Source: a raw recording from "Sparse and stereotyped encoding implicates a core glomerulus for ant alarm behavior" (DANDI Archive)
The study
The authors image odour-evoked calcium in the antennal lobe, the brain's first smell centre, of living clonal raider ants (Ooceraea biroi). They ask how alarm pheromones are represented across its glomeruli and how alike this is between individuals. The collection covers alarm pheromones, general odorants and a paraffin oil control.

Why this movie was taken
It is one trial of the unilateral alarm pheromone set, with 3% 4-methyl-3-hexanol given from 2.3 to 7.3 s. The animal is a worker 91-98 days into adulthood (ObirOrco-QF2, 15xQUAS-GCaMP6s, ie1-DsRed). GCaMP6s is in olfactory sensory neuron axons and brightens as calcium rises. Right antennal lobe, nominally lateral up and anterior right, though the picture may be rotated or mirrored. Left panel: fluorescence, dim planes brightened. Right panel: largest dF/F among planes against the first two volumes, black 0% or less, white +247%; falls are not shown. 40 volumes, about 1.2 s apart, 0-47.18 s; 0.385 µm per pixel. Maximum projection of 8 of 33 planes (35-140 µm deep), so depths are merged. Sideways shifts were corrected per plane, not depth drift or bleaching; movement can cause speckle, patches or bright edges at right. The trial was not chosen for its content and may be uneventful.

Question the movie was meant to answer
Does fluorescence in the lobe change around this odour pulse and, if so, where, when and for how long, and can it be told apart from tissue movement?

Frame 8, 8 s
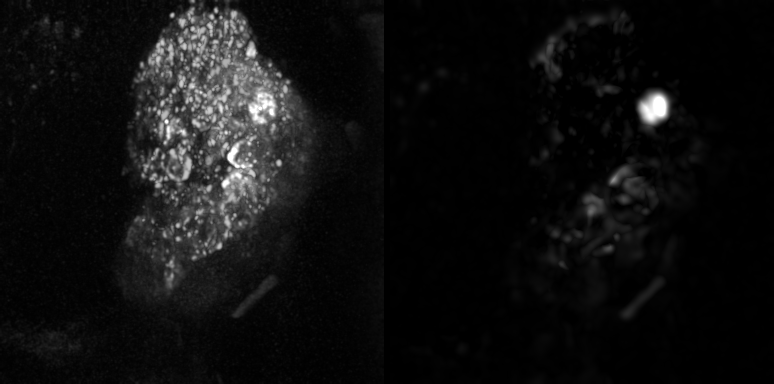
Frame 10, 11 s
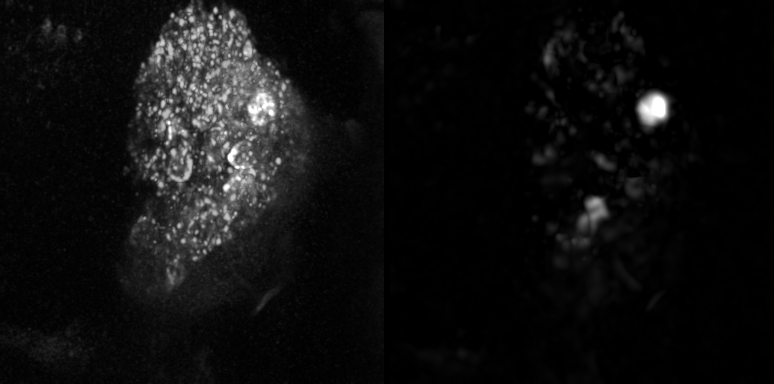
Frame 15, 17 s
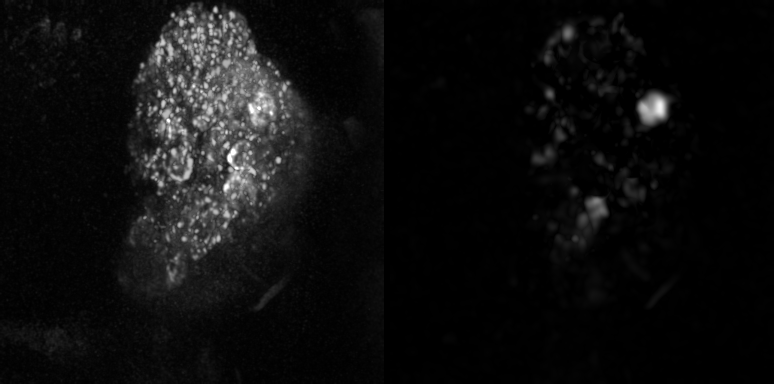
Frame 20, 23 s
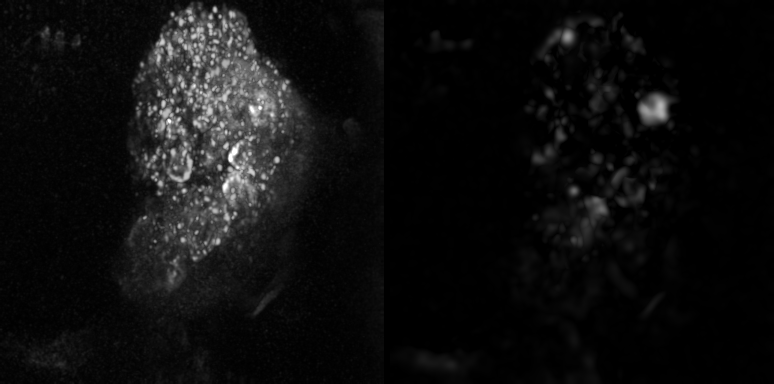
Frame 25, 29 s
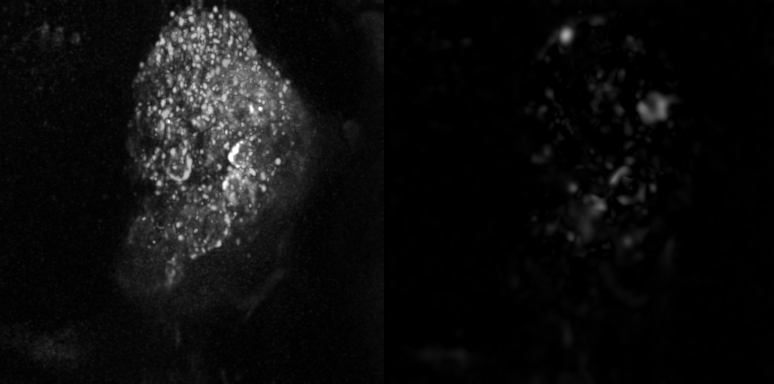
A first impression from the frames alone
One strong sensory input outlasts a 5 s odour pulse by more than 20 s. Seen: the territory is faint at 6.1 s, clear at 7.3 s and near the display ceiling at 8.5-10.9 s. It then fades in place, halving about every 9 s from 17 s, and reaches speckle level near 34 s. Its terminals also brighten in raw fluorescence, while neighbouring terminals stay put and do not fade with it. Known: GCaMP6s decays within seconds in other neurons, so the sensor alone is an unlikely cause. Inference: odorant may linger at the antenna or in sensillum lymph, receptor neurons may keep firing, or terminals may clear calcium slowly. A persistent alarm input could matter for behaviour, but slow odour clearance is the simplest explanation.

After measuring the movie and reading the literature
Ant smell-centre response outlasts a brief alarm odour
In a live ant's smell centre, a patch about 11 micrometres wide lights up several seconds after an alarm odour is switched on and stays above background for about 25 s after the valve closes; the same slow fade was seen in 4 of 4 trials (3 ants), lasting 19 to 30 s, but what causes it was not tested.

The cause of this tail could not be tested: there is no odour measurement, spike recording, pulse-length series or oil control among the movies offered.

What is seen: when this ant was given 4-methyl-3-hexanol, one of its alarm pheromones, a rounded territory about 11 µm across near the lobe's edge lit up strongly and faded slowly. It first clears noise at 7.3 s, peaks near 9.7 s at about 245% above baseline, is at half of that at 24 s and at a quarter at 31.5 s, and stays above random lobe patches until 32.7 s. From the first unclipped frame its half-time is 8.5 s (7.7-9.3 s), and the left fluorescence panel agrees. It stays in place, and its neighbours do not fade with it. The observation is right, with repairs: the faint signal at 6 s is barely above chance, the peak is clipped, and a second slow territory is present.

It repeats in 4 of 4 hexanol trials from 3 ants, with half-times of 7-9 s. Lasting more than 20 s after the valve closed holds in 2 of 4, both from this ant; the other two ants reach about 19 s.

What it means is inferred. The territory responds about 5 s after nominal onset in all four trials (7.3-8.5 s). The record gives a trigger at 3 s, and the laboratory's later paper treats frames 1-5 as before the response. Odour probably arrives late and leaves gradually, which shortens the overhang by about 5 s. The rest may be odour clinging to vial, tubing or antenna, receptor neurons still firing, or slow recovery of calcium and sensor. Two measurements go against one shared lingering odour: some territories start earlier (3.6-6.0 s), though movement may contribute, and fade rates differ within a trial (4.5 against 14.5 s in one heptanone movie). Differing receptor sensitivity could explain the latter. Rates of the weaker territories differ between panels, so this is a lead only. The sensor alone is unlikely but not excluded, because the fast cases are also weak.

The source paper could not be opened. The nearest paper I opened, the follow-up PMC11265976, plots full time series for alarm-sensitive glomeruli, sums them to frame 40 and notes a slower decline for one odour with age. Prolonged sensory-axon calcium is also known in flies with verified pulses. Left as new are only decay figures for this odour and dose. It is a real but ordinary feature, and a warning not to read valve times as odour times.

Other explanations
Receptor neurons or terminals stay active after odour has gone. For: fade rates differ between territories in one trial, non-overlapping intervals in main and other5; 27% of Drosophila ORN axon responses are 'prolonged' under PID-checked pulses. Against: late onset suggests slow delivery; no odour or spike measurement. About 0.25.
Slow GCaMP6s or calcium clearance alone. For: very strong, clipped signal; strong load slows recovery (established knowledge). Against: fade of 4.5 s in other5 (134,214) and 4.9 s in (210,188) of other3 with the same sensor, but those signals are weaker, so this is not a clean test; and (182,231) in other5 is as weak yet slow. About 0.15 as main cause.
Movement, depth drift or bleaching. For: 12% loss of lobe fluorescence, late surround speckle, slow-rising random discs in 3, 3 and 12 of 300 (main, other6, other2). Against: blob stays in place, neighbours do not follow; bleaching cannot make a rise. Under 0.03 for the main tail; may shape the last 10 s and some weaker territories.
Air-flow or mechanical response. For: no oil control. Against: heptanone in the same ant gives at most 17% at the matched position, but the rigid match is unreliable. Under 0.05.

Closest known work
Nearest, opened: PMC11265976. Same: laboratory, ant line, method; full-length time series of alarm-sensitive glomeruli, response summed to frame 40, and a remark that PGb responses to 3-hexanone 'declined more slowly in old versus young ants'. Differs, and what is left as new: decay times for 3% 4-methyl-3-hexanol, and the within-trial difference in fade between territories. No odour-clearance test appears in the passages read.
PMC5960692 (opened): Drosophila ORN axon calcium with on, off and prolonged responses, near-rectangular PID-checked pulses. Differs: general odorants, most positive responses reach baseline within the 20 s after offset, and post-odour patterns do not resemble odour patterns.
PMC3499765 (opened): Drosophila OSN dynamics depend on receptor type, delivery PID-checked. Differs: spikes, pulses up to 2 s, no 20 s tail in the passages read.
PMC9941220 (not opened; abstract only): alarm pheromone and behaviour of this ant.

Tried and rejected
Repeated or spliced frames: none. Lateral motion: 0.3 px or less. Random-disc null: far below the signal. Single-exponential fits with free offset were unstable (half-time 15.7 s with a negative offset in main) because of clipping and drift; unclipped windows with surround subtraction and bootstrap replaced them. 
Could the processing have made it? The right panel is a rectified maximum over 8 planes with early-frame baseline, which biases speckle upward and can mix depths; the left panel is also a maximum projection, with planes rescaled, but it needs no baseline and shows the same rise and, in the main territory, the same halving (10.9 s in both). Projection therefore did not create this tail, though it may merge two overlapping glomeruli. For weaker territories the panels disagree: (205,206) 18.1 against 25.4 s, (163,255) 9.7 against 24.2 s, (210,188) 4.8 against 14.5 s, (182,231) 14.5 against 26.6 s, (141,265) 26.6 against 15.7 s, so their exact rates are not trusted. 
Only 8 of 33 planes are included and single planes were not available. Rigid matching between movies missed the visible spot in other6 by about 18 px, so glomerulus identity across ants or odours, or as PGa or PGb, is not claimed. A search on GCaMP6s decay was refused for lack of budget.

